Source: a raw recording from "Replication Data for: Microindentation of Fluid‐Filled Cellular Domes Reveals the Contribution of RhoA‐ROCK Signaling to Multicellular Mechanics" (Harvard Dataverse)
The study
The authors indent fluid-filled domes, places where a cultured cell monolayer lifts off the dish, with a micro-tensiometer to probe how RhoA-ROCK signalling affects multicellular mechanics. Cell type and species are not stated; a lab sheet suggests iPSC-derived choroid-plexus-like epithelium (inferred).

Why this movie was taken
It belongs to a permeability assay with 4 kDa dextran. Nine fields were each recorded twice at '0hr' and twice at '2hr' of Rho activation, without an untreated time-matched control. This is field 6, second '0hr' run, begun 12 min after the first began; it is taken as baseline, but whether activator had just been added is not recorded. Live monolayer, top view, one confocal plane, 4x/0.2 NA, 3.04 µm/pixel, field 3.1 mm wide. Grey is 488 nm-excited fluorescence, inferred to be dextran; darker areas then have less dye in the optical section. No cell label is recorded, domes are not annotated, and the bright specks are unidentified. Four frames, 78 s apart, 0 to 234 s. Dextran and drug addition times are not recorded; no stimulus is recorded during the movie. Contrast is fixed within this movie, with the brightest specks clipped, and brightness cannot be compared between movies. A weak 561 nm channel is omitted.

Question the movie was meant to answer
How is the dextran signal distributed across this field at baseline, and does it change over about 4 min?

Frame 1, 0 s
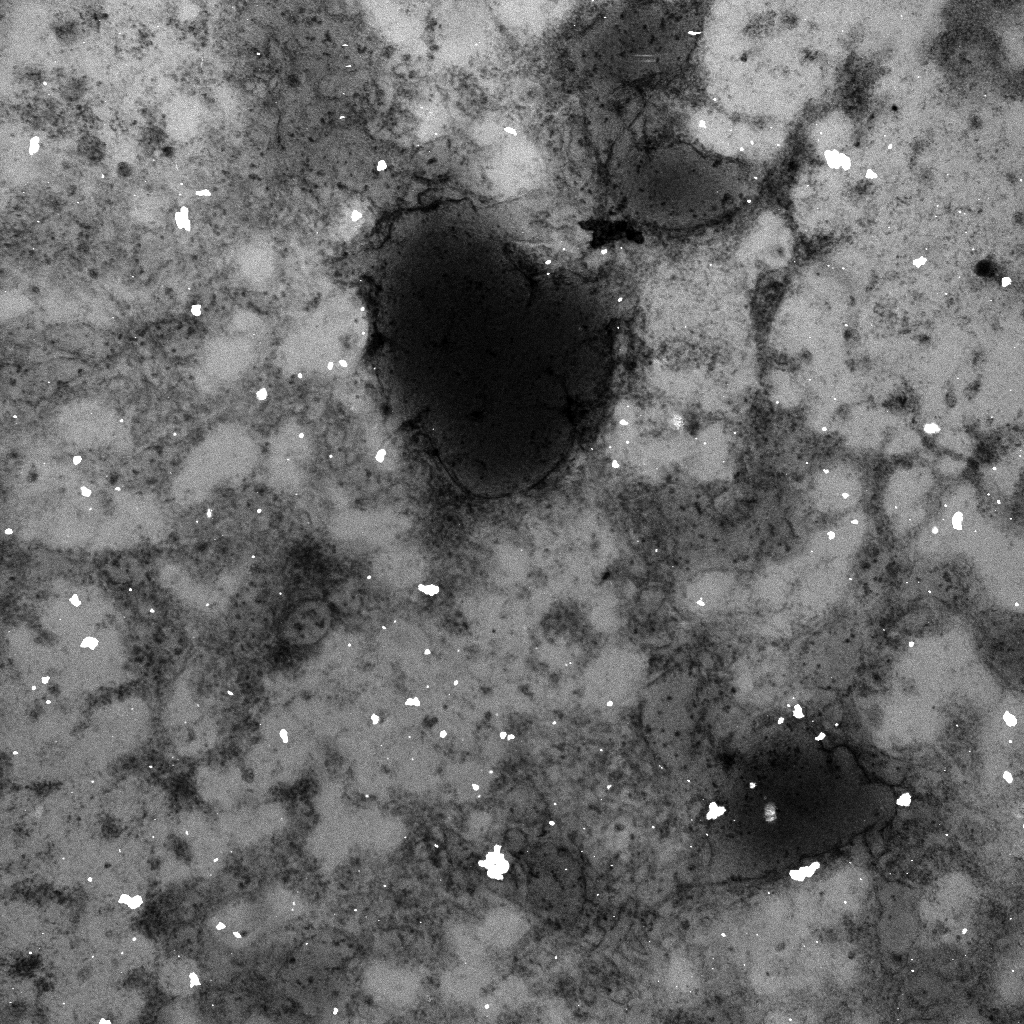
This is a cultured epithelial monolayer, probably choroid-plexus-like. In dome-forming epithelia generally, cells pump ions toward the dish, water follows, and tight junctions hold the fluid in, so pressure lifts poorly attached patches into domes. Choroid plexus normally secretes the other way, driven by apical Na+ pumps, across relatively leaky junctions (PMC5508927), so fluid under this sheet would need altered polarity or another cell type. RhoA-ROCK signalling drives actomyosin contraction, which tensions the sheet and can loosen junctions. The assay asks whether 4 kDa dextran, presumably added above the cells, gets past that barrier; small dextrans cross mainly between cells, so entry would report leakier junctions.

At this presumed baseline, three regions largely exclude dye and are probably domes: a heart-shaped one about 0.7 by 0.9 mm, a smaller, paler one beside it, and one toward the opposite corner. A possible fourth, about as pale as the small one, is cut off by the edge of the field next to it. Creases along parts of their margins suggest sheet folding where it meets attached cells, though the dome in the opposite corner fades gradually on one side. The large region's deep darkness fits a sealed lumen filling the optical section. The paler ones may be shallower, with dye above the sheet sharing the thick section, or may already contain some dextran; one frame cannot separate these. A star-shaped body beside the small dome is darker than any dome and is probably opaque debris or crumpled tissue. Elsewhere, mottled darker tracts are probably cells and debris displacing dye, between smooth dye-rich pools. Low signal can also mean thick tissue, so exclusion alone does not prove tight junctions.

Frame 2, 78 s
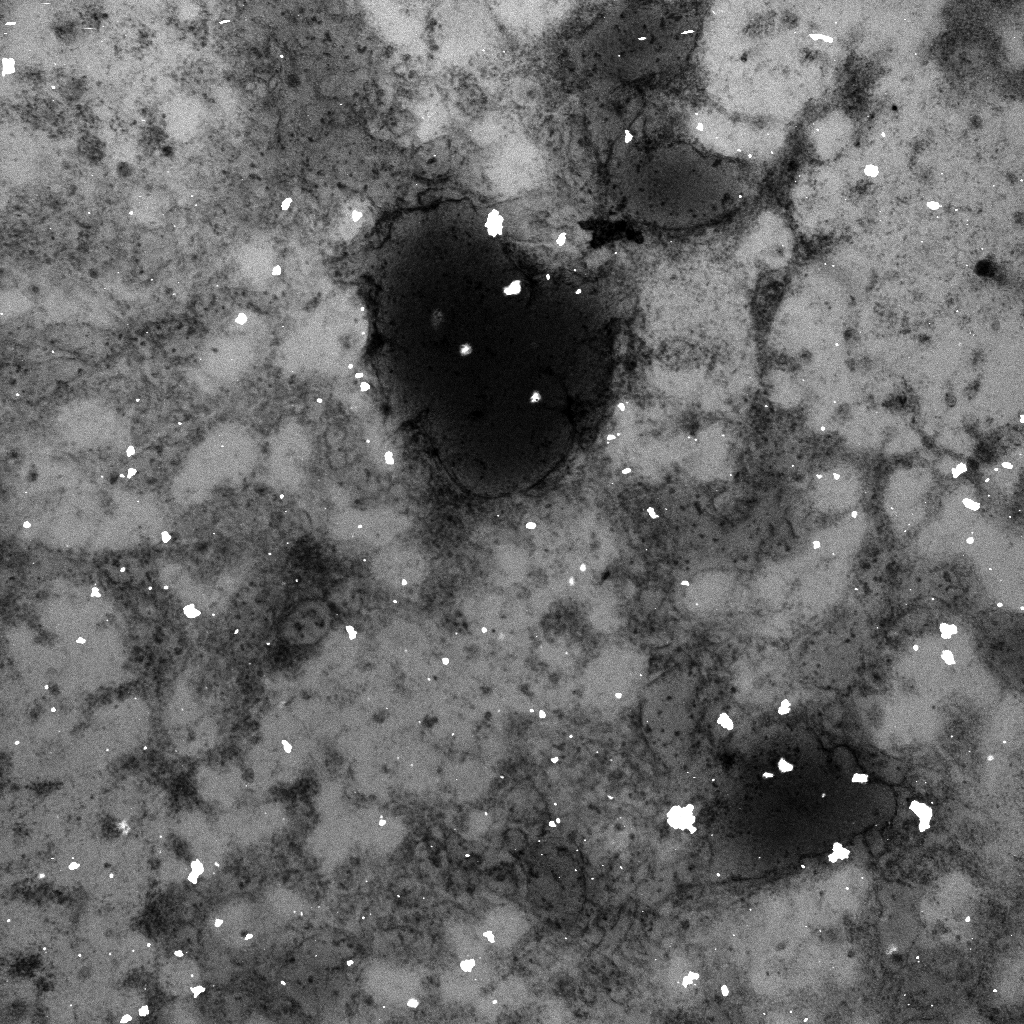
The epithelium holds steady over these 78 s. All three probable domes, and the possible fourth at the field edge, keep their outlines and creased margins, and the surrounding mottled tracts and dye-rich pools stay in place, so there is no sign of contraction, collapse or refilling. If these are pressurised lumens, fluid pumped in roughly balances fluid leaking out on this timescale.

Dextran exclusion also persists, with no bright plume spreading inward from any rim. Signal fell by about 3% in the pools and by a similar small amount in the domes, a field-wide dimming rather than dye movement. A 4 kDa dextran should diffuse roughly 0.15-0.2 mm in this time (from its mobility in water, PMC3821608), so a large tear opening at a rim would probably show; slow seepage across many junctions could still be too small to see.

What did change is the bright specks. They became more numerous, by roughly a fifth, and most have moved, including several now lying over the large dome, while a few stay put. The movers are probably aggregates or debris drifting in the medium above the sheet and settling onto it, and the fixed ones may be stuck to cells. Their arrival over a dome is therefore not evidence of dye entry.

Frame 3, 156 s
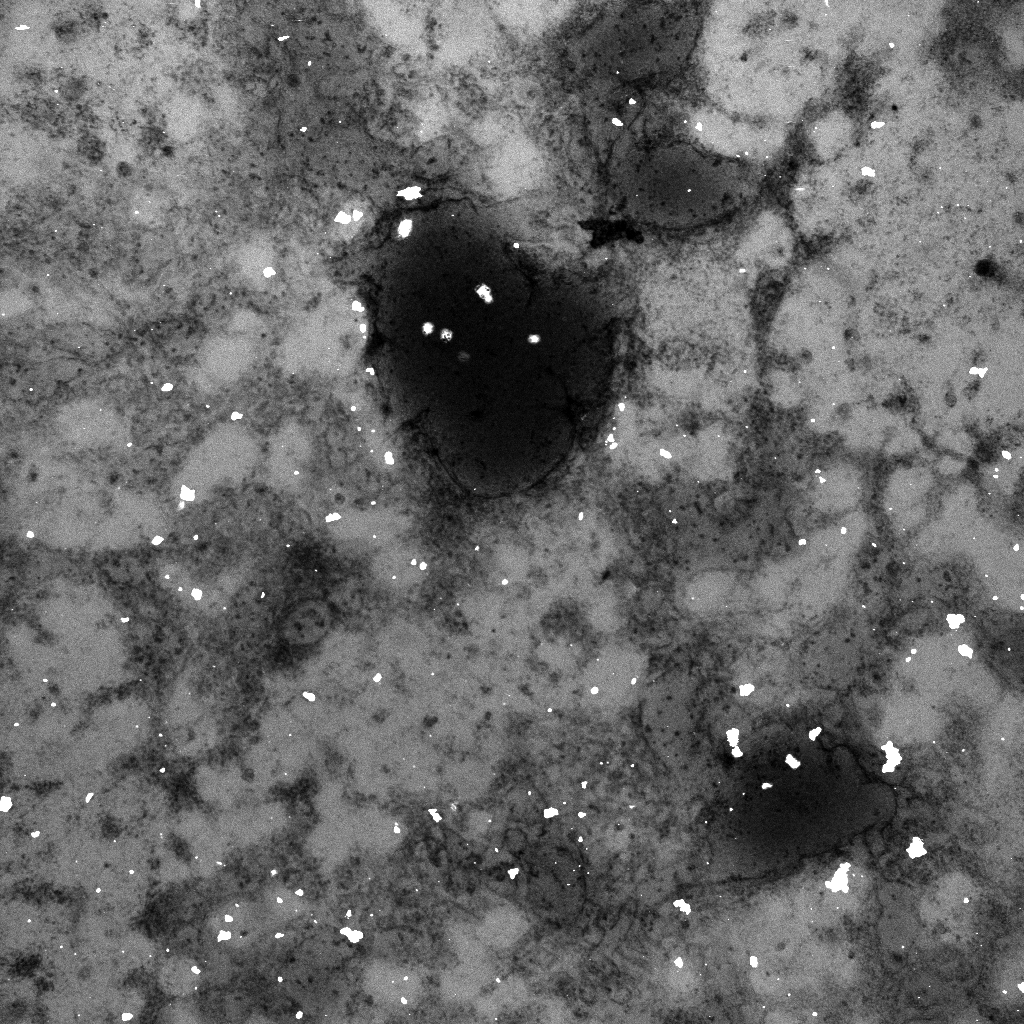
The epithelium still holds its shape: the creases around all three probable domes stay in place, so contraction or deflation large enough to see has not begun. The dome interiors have not visibly filled either. Over 156 s a 4 kDa dextran could diffuse roughly 0.2-0.3 mm, comparable to the large dome's half-width, so a wide opening formed at its rim since the start should by now have brightened the lumen next to it. A narrow opening would admit dye far more slowly, and fluid escaping under pressure would oppose its entry. The case is therefore stronger against a large tear only; slow paracellular seepage or a small leak remains possible, as does dye already equilibrated in the paler domes.

The loose specks have rearranged again, while a few along the large dome's margin have stayed put, perhaps lodged where the sheet folds down to the attached cells. Several specks over that dome look rounder and dimmer than most elsewhere, as they would if they lay out of focus above a raised roof. Having little dye behind them would also dim them, and specks inside the lumen could look similar, so this hints at height without proving it.

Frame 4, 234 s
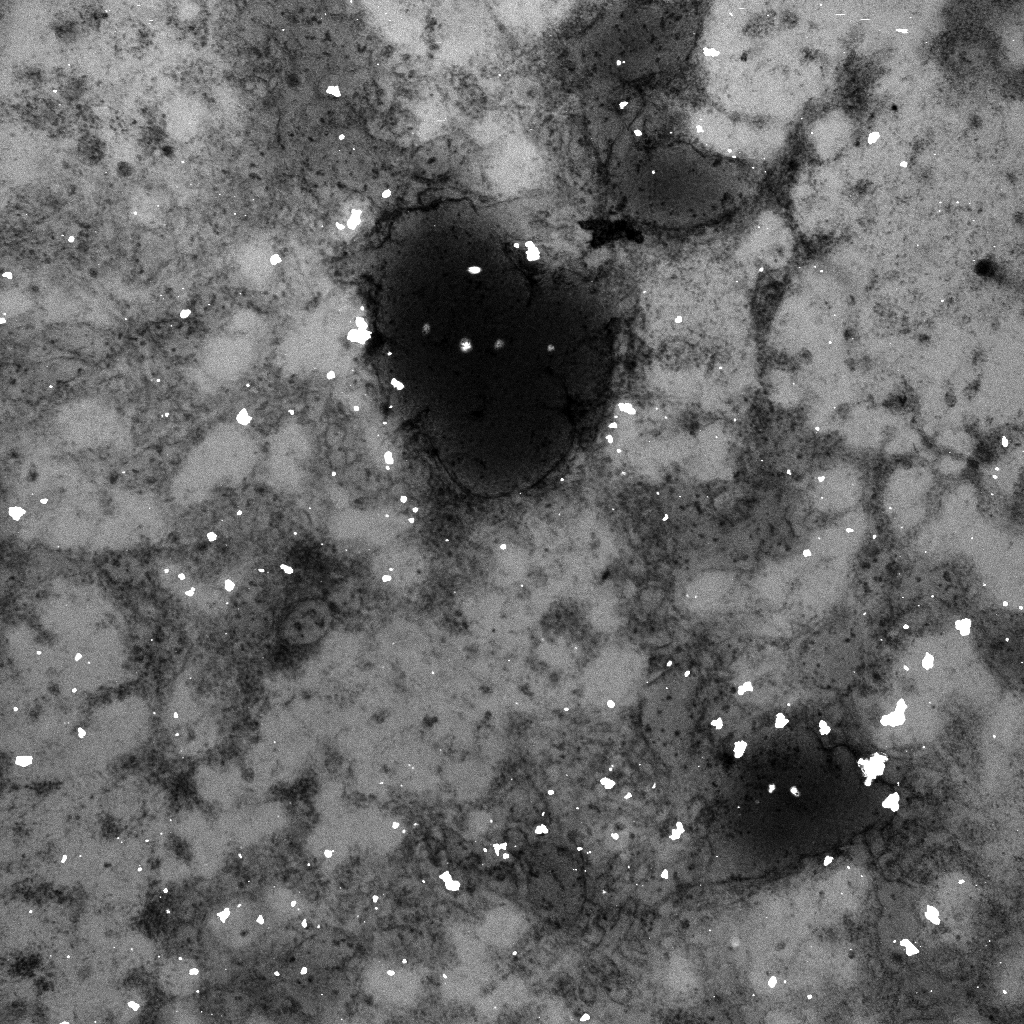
The epithelium ends the recording as it began: all three probable domes, and the possible fourth at the field edge, keep their outlines and creases, and their interiors show no visible filling with dextran. Relative to the dye-rich pools, each has changed by less than about 1% of the pool signal since the start. Over 234 s, any pumping into the lumens and leakage out must nearly balance, and paracellular dye entry, if any, is too slow to see. That is what sealed domes would do: in MDCK domes, injected FITC-dextran stayed inside for 5 min (PMC6934680). Dye already equilibrated in the paler domes would also look steady.

Only the loose specks clearly changed: they moved again and became still more numerous, now by over a third since the start, as if debris or aggregates were still settling from the medium. Those now over the large dome, and two near the middle of the dome in the opposite corner, look smaller or rounder than the compact clumps around that second dome's rim. This fits specks resting out of focus on raised roofs, though some could be inside. So this baseline shows stable dye exclusion, without proving tight junctions or measuring permeability.

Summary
This epithelial monolayer, probably choroid-plexus-like, appears to enclose fluid under patches of lifted sheet. In dome-forming epithelia generally, ion transport draws water beneath the cells, tight junctions limit its return, and RhoA-ROCK-driven actomyosin contraction tensions the sheet and can loosen junctions. Choroid plexus normally secretes apically (PMC5508927), so fluid below the sheet sits awkwardly with that identity. Here 4 kDa dextran, presumably added above, would report leakage into those lumens.

At 0 s, three probable domes, and a possible fourth cut off by the field edge, carry less dextran signal than their surroundings. The heart-shaped one, about 0.7 by 0.9 mm, is the darkest dome; the others are paler, perhaps because they are shallower or already contain some dye. At 78, 156 and 234 s all keep their outlines and creased margins and show no visible filling. The sheet therefore neither contracted nor collapsed visibly, and if the lumens are pressurised, fluid gain and loss were nearly balanced. Only the loose specks clearly changed, moving and growing in number by over a third, probably as debris drifting in the medium and settling, while a few beside the large dome stayed put.

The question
Partly answered. Dextran signal is uneven: among broad areas it is lowest in the large probable dome, intermediate in the paler ones and the mottled tracts, and highest in smooth pools between them. Part of the brightness gradient across the field is probably uneven illumination, since other fields share it. The pattern is visible at 0 s and persists to 234 s: apart from a field-wide dimming of about 3%, dome signal relative to the pools changed by less than about 1% of the pool signal. The earlier recording of this field, begun 12 min before, already shows the same domes excluding dye, so the pattern is not just a brief lag after dye arrival during this movie. That argues against wide breaches, but not against slow paracellular entry or a narrow leak. Permeability cannot be judged, because dye and drug timing, dye concentration above and below the sheet, and dome height are unknown. Nor does stability show what Rho activation does; that needs a time-matched untreated control.

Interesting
1. The dome in the corner opposite the small one has a sharp, creased margin on one side and a gradual one on the other. The sheet may rise steeply from one edge and slope gently from the other, perhaps through uneven adhesion. Moderate confidence in the asymmetry, low in the cause; membrane-labelled z-stacks and adhesion staining would test it.

2. The smooth dye-rich pools keep their shapes throughout. They could be gaps or thin areas in the sheet, or lumens already filled with dextran, which would mean some patches leak. Low confidence; nuclear and ZO-1 staining, with z-stacks, would separate these.

3. A rounded structure with an interior about 0.15 mm wide, beside a mottled tract, holds small dark bodies inside a ring, with dye signal between them. It could be a small cyst or blister that admits dextran, or a debris-filled pit. Low confidence; high-magnification z-stacks with membrane and viability dyes would tell.

4. In the earlier recording of this field the specks were few, steady in number and mostly fixed; here they cover roughly four times the area, most move, and they keep accumulating. Something may have stirred or been added to the medium between the recordings, possibly the activator, so the baseline label deserves caution. Moderate confidence in the difference, low in the cause; a log of additions would settle it.

